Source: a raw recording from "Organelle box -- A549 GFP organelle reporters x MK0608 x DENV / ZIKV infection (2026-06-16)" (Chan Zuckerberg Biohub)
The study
Live human A549 lung adenocarcinoma cells carrying a GFP organelle marker and an mCherry virus reporter are filmed in 3D on a spinning-disk confocal, with or without dengue or Zika virus, and with MK-0608 (an inhibitor of viral genome replication) or its solvent DMSO.

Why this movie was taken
It is one of 9 fields of the uninfected, DMSO (vehicle) condition, a control for the Zika-infected and drug-treated wells. Fields of one well may overlap and are not independent replicates. Top left: GFP-SEC61B (endoplasmic reticulum), maximum projection that may not span the whole cell depth. Top right: label-free phase, one plane. Bottom left: mCherry pAL17, a Zika translocation sensor; from general knowledge, such sensors are anchored in the endoplasmic reticulum and move into the nucleus once cut by viral protease. Bottom right: merge, GFP green, mCherry magenta. Four frames, at 0, 6, 12 and 18 h after the first; 0.353 µm per pixel. Fixed contrast, gamma 0.7; the brightest parts can saturate. No bleaching, drift or focus correction. Cells can move, divide or detach unseen between frames.

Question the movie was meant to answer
Without virus or drug, how do the cells, the endoplasmic reticulum marker and the sensor look over 18 h, and do they change?

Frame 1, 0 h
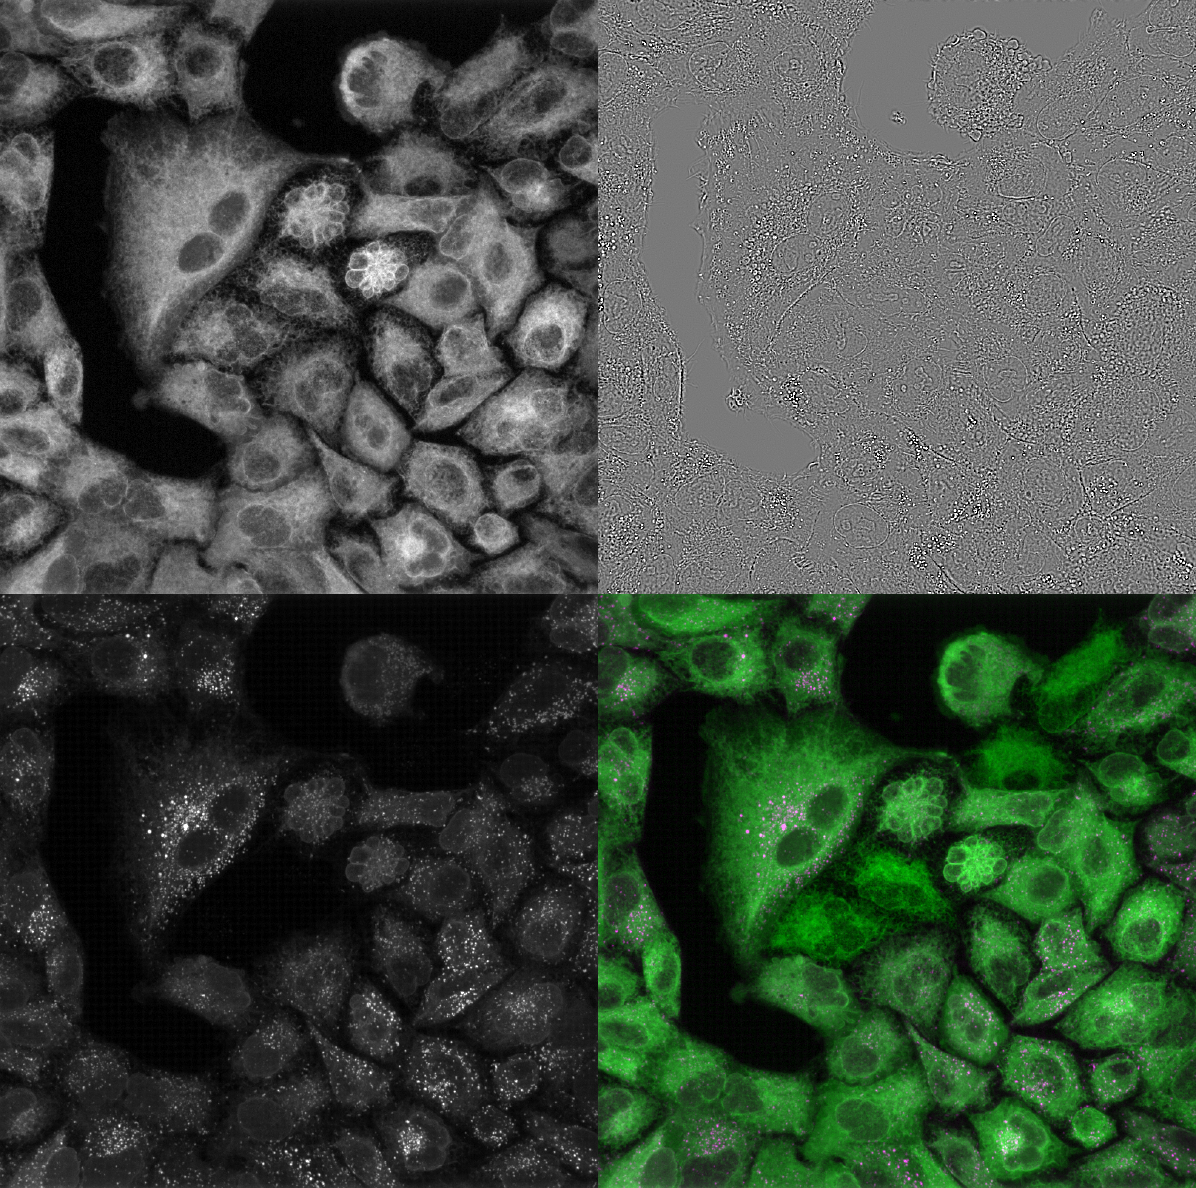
These A549 cells form an epithelial-like sheet, still open over about an eighth of the field, in which the endoplasmic reticulum (ER) is both the object of study and the sensor's presumed anchor. SEC61B belongs to the ER's protein-translocation channel, and its GFP tag traces a continuous membrane system: nuclear envelopes, dense perinuclear ER and a finer network toward cell edges. Zika and dengue replicate on ER membranes, and in a comparable ER-anchored reporter their protease releases the fluorescent protein into nuclei while mock-infected cells show no rise (PMC9640912). With neither virus nor drug here, this field tests how stable ER and sensor are on their own.

At the start, the sensor appears largely uncleaved: it gives a weak ER-like haze and nuclear rims, most nuclei hold roughly half their cytoplasm's mCherry, and an occasional one merely matches it. Many cells also hold bright mCherry puncta with no matching SEC61B spots, probably lysosomes or autophagic bodies, where mCherry resists degradation, though aggregates are possible. A few SEC61B-positive cells show almost no sensor, so they could not report protease activity.

The population is already heterogeneous. A very large, spread cell beside the gap has two nuclei, two neighbours have nuclear envelopes divided into petal-like lobes, and in all about a third of the cells have lobed or multiple nuclei, probably after faulty divisions. A rounded cell with a knobbly surface in phase keeps a SEC61B-outlined, notched nucleus, so it is not in mid-mitosis; it may be blebbing, stressed or poorly attached.

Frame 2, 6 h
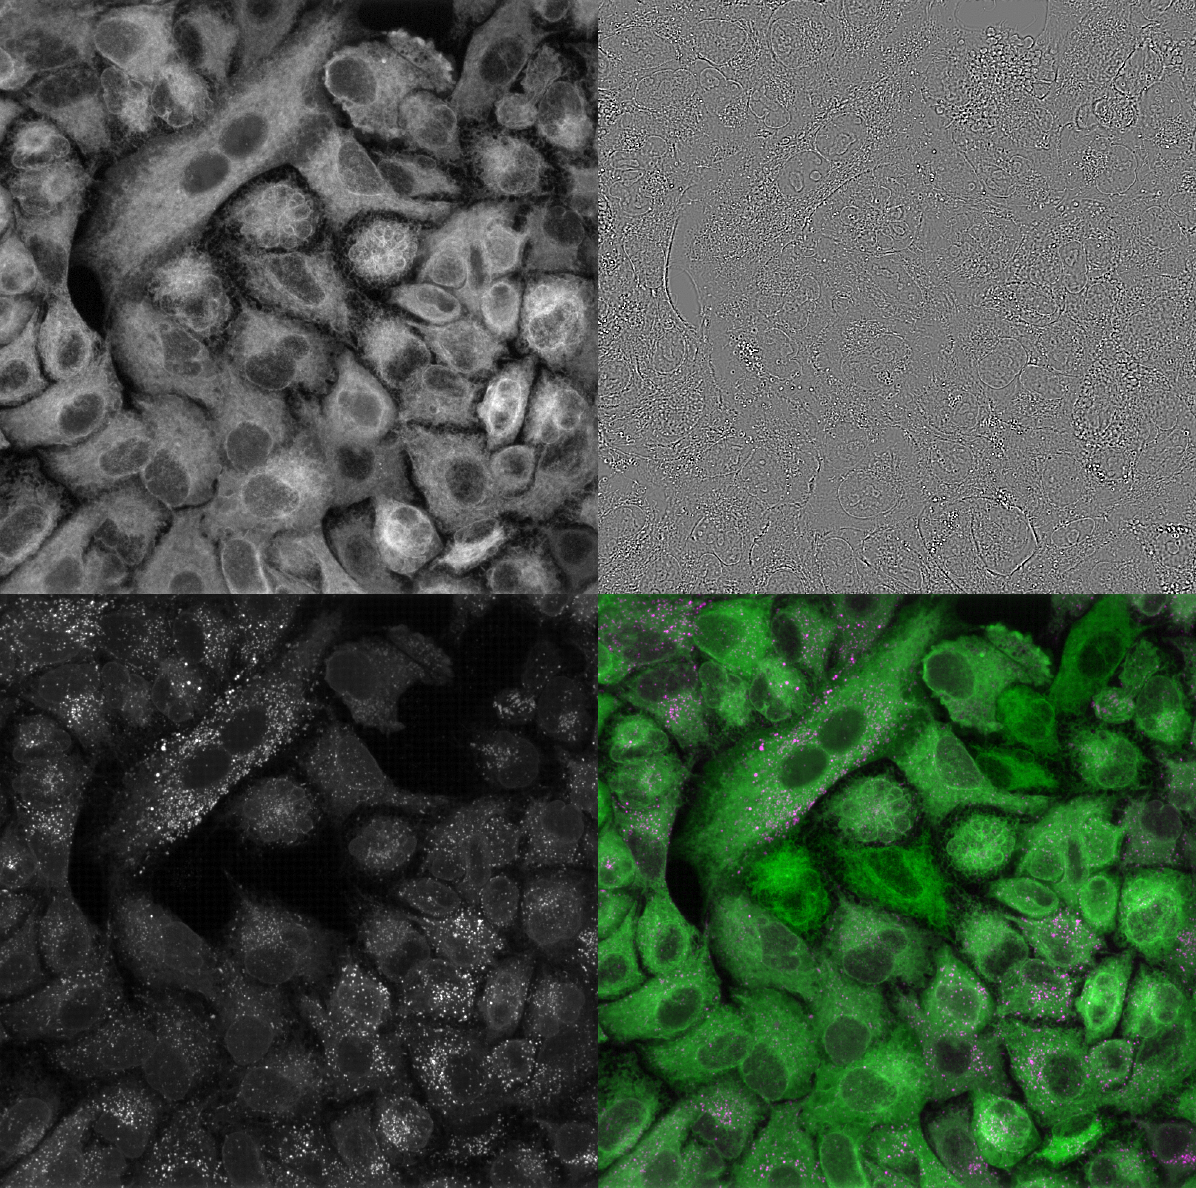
The sheet has nearly closed its gap, from about 13% of the field to 1-2%, leaving only a small opening on the left and a sliver at the top. Cells around it probably crawled and spread into the free space. Divisions may have added cells, but six hours passed unseen. The giant binucleate cell changed from a broad fan into a long band spanning the former gap, and its mCherry puncta, first gathered beside the nuclei, now run along its length. Probable lysosomes or autophagic bodies could redistribute this way along microtubules as the cell reshapes.

The ER remodels with cell shape but keeps its nuclear envelopes and network. Both petal-like nuclei persist, so this shape lasts at least six hours in these cells and is not a passing stage of mitosis. The formerly rounded cell, if the same one, has spread with an intact oval nucleus and a ruffled edge. Its surface is still knobbly in phase, so the knobs are compatible with attachment and spreading, and death is unlikely.

Puncta look more numerous in several cells and the sensor haze is slightly brighter, yet the sensor has not visibly filled nuclei, as expected without viral protease. The sensor-poor cells remain so, suggesting stable differences in expression.

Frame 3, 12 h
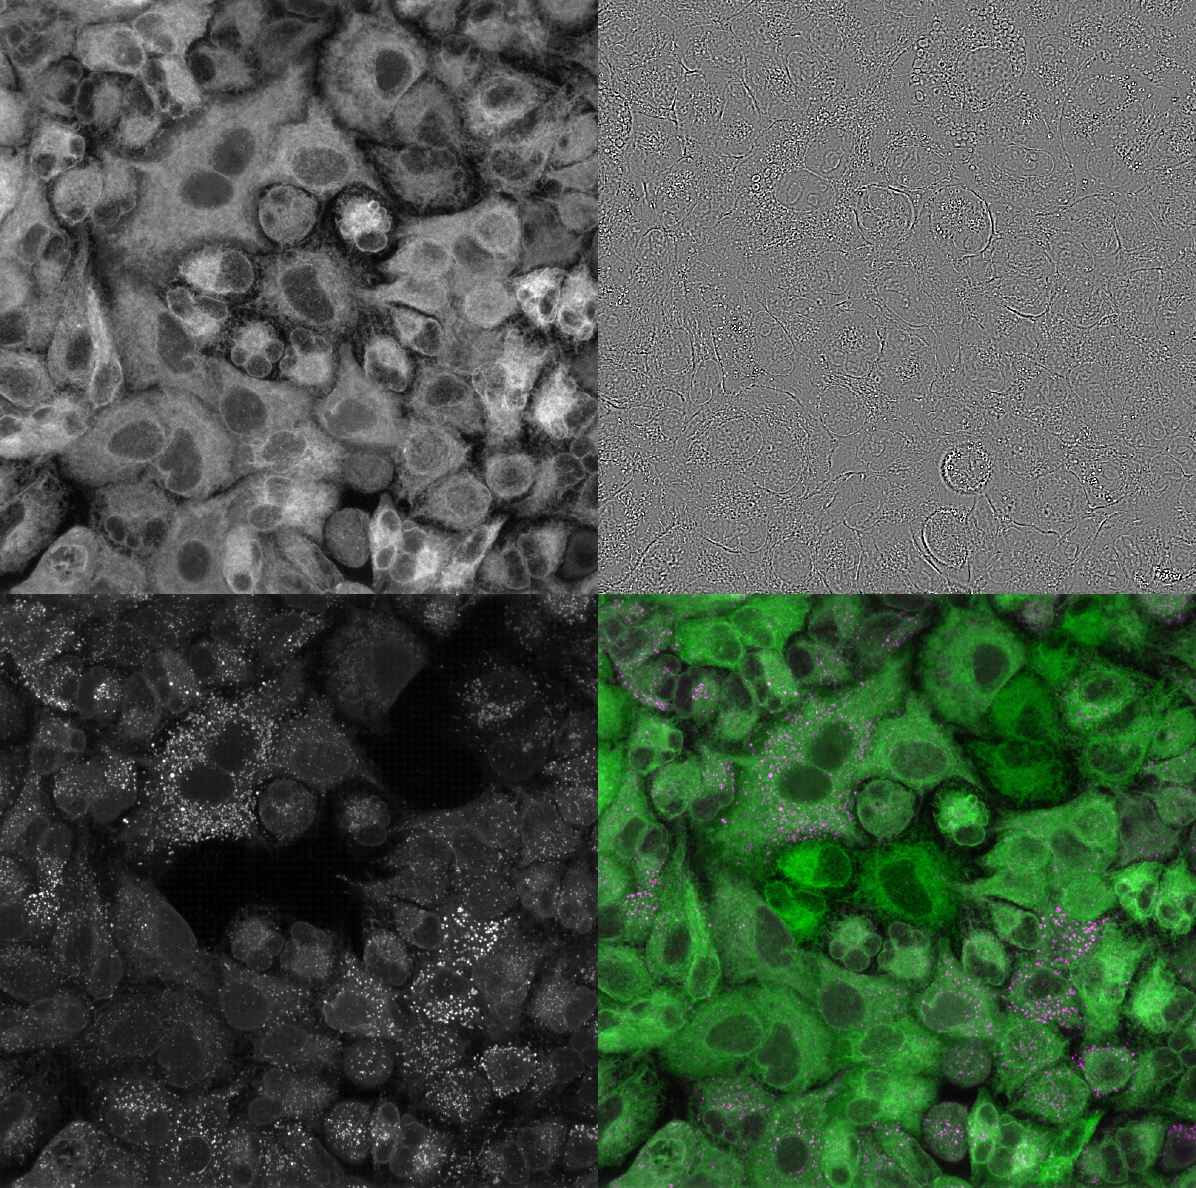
The sheet has closed its last opening and grown more crowded, and division now shows in the cells themselves. Two weakly SEC61B-positive cells that were flat with clear nuclei at 6 h are now smooth, rounded and without a visible nuclear envelope, so they are probably in mitosis. Near the lower-left corner another cell's nuclear rim is broken, and ER and sensor signal reach between dark, chromosome-like bodies, as when the envelope breaks down. Where one sensor-poor cell lay beneath the giant binucleate cell, two smaller ones now sit side by side, and a nearby cell with a lobed nucleus seems likewise replaced by two. These probable daughters inherit the parent's sensor level, but several have nuclei split into rounded lobes.

SEC61B now outlines lobed or multiple nuclei in nearly half the cells, up from about a third at 0 h, as expected if chromosomes are missegregated and envelopes reform around separate groups. Without virus or drug, the cause could be the cell line, its engineering or imaging stress. Both petal-nucleus cells appear to have rounded; one has lost its clear lobes, perhaps entering mitosis.

The giant cell has shortened to a smaller footprint, and its more numerous puncta surround the nuclei. Elsewhere puncta are bright in some cells and sparse in others. The sensor haze is brighter than at 0 h, but it fills no nucleus clearly, so there is still no protease-like response.

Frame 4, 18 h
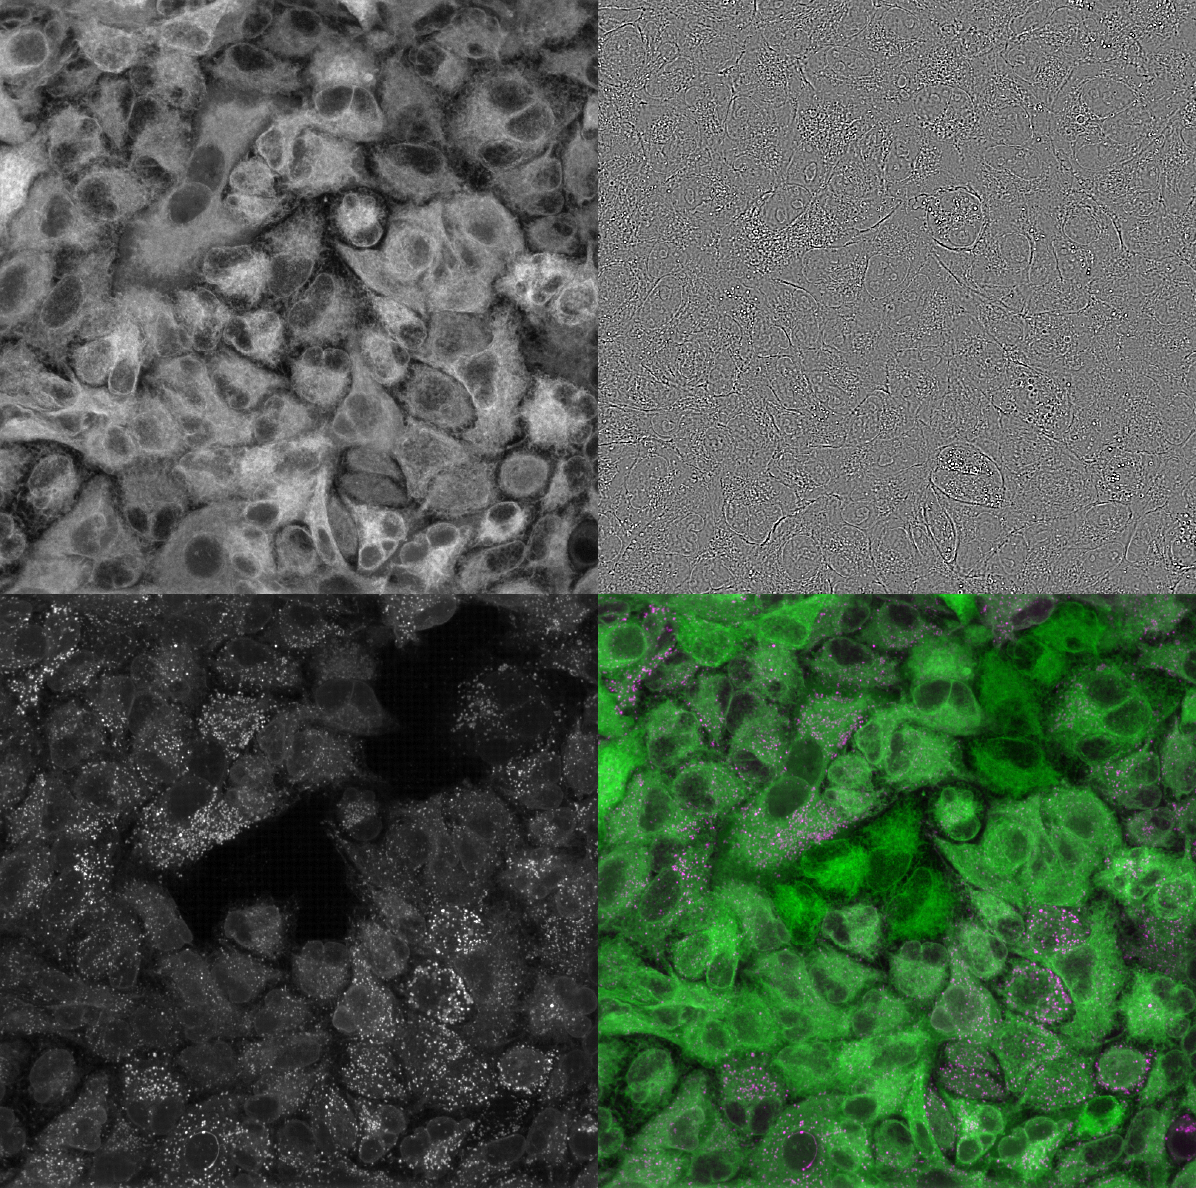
The sheet keeps packing in cells, and division is the likeliest source: about 50 cells at 0 h have become nearly 90. Where one rounded, probably mitotic cell stood at 12 h, two half-moon cells now lie pressed together inside one outline in phase, as daughters would; narrow, dim tissue replaces the other. Where one large sensor-poor cell with a single nucleus lay, two smaller ones now lie side by side, each with a mostly whole nucleus, so not every division here seems to fragment nuclei. The once-knobbly cell near the top, if the same one, now holds two abutting nuclei instead of one oval nucleus, perhaps after failed cytokinesis. The large binucleate cell near the lower left is no longer recognisable among smaller cells, several with lobed nuclei.

One petal-nucleus cell is still rounded, with bright ER and a few separate nuclear lobes, which fits a lasting interphase abnormality better than mitosis. Its rounded partner is gone; small cells with lobed nuclei near its place may be its daughters. The giant cell has narrowed, its nuclei still touching and its puncta flanking them on both sides, about two thirds toward one end.

Sensor puncta persist and sensor-poor cells stay dark. The sensor haze is about half brighter than at 0 h, through accumulation or because crowded cells are thicker. Most nuclei remain near half their cytoplasm's mCherry and an occasional one matches it, as at 0 h, so no nuclear entry appears. This control's baseline therefore includes crowding, a brightening sensor, puncta and abnormal nuclei, none of which alone would indicate infection.

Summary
A549 cells form a sheet whose ER must be rebuilt as they crawl, spread and divide. SEC61B traces that ER, and the sensor presumably sits in the same membranes until viral protease frees it. At 0 h the sheet had a wide gap (about 13% of the field); by 6 h neighbours had nearly closed it, and by 12 h it was confluent. Cell number rose from about 50 to nearly 90 by 18 h, probably mainly through division: at 12 h two cells had rounded and lost their visible nuclear envelope and a third had a broken nuclear rim, and by 18 h one rounded cell had been replaced by a half-moon pair. The ER kept its network and nuclear envelopes in interphase cells, but lobed or multiple nuclei, already in about a third of cells at 0 h, reached nearly half at 12 h. A giant binucleate cell went from a fan (0 h) to a long band (6 h), then shortened (12 h) and narrowed (18 h), without visibly dividing. The sensor remained a weak cytoplasmic haze with nuclear rims and bright puncta, probably lysosomal or autophagic, and the haze brightened steadily. Sensor-poor cells stayed dark throughout.

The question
The movie answers this partly. Cells change considerably: the gap closes between 0 and 12 h, crowding continues to 18 h, and abnormal nuclei become more conspicuous at 12 and 18 h. The ER remodels with the cells without obvious network collapse, and its signal rises by about a quarter. The sensor haze rises by about half, as it also does (by 35-40%) in two other fields of this well, but its place does not change: in every frame most nuclei hold roughly half their cytoplasm's mCherry and an occasional one matches it. In a Zika-infected DMSO field of the same set, by contrast, many nuclei outshine their cytoplasm by 12 h and most by 18 h. Puncta rise by about 70% over the field, no more than the cells do, so accumulation per cell is not shown. Projection, cell thickness and six-hour gaps limit finer claims, and one field cannot represent the well.

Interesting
First, lobed and fragmented nuclei become commoner without virus or drug. Missegregation, failed cytokinesis or imaging stress could cause this; the early abundance means they do not all arise during filming. The increase is a count by eye and its cause is unknown. Filming every few minutes with a DNA dye, and comparing unilluminated and parental cells, would separate these.

Second, mCherry puncta lack SEC61B counterparts. Sensor may be delivered to lysosomes, where mCherry keeps its fluorescence and GFP is quenched (PMC11864615). In the giant binucleate cell they rise by about half to 12 h, then fall back at 18 h as the cell narrows, so part of the change may be packing and overlap. I am moderately confident about lysosomes, less so about accumulation. LAMP1 staining, bafilomycin and a pH-insensitive ER tag would test this.

Third, sensor-poor cells stay in two patches, keep SEC61B, and gain probable sensor-poor daughters. This suggests heritable silencing or absence of the sensor gene. The persistence is clear, the mechanism a guess. Sorting these cells, measuring transgene copies and treating with a chromatin-derepressing drug would distinguish the two. They must be excluded when scoring infection.

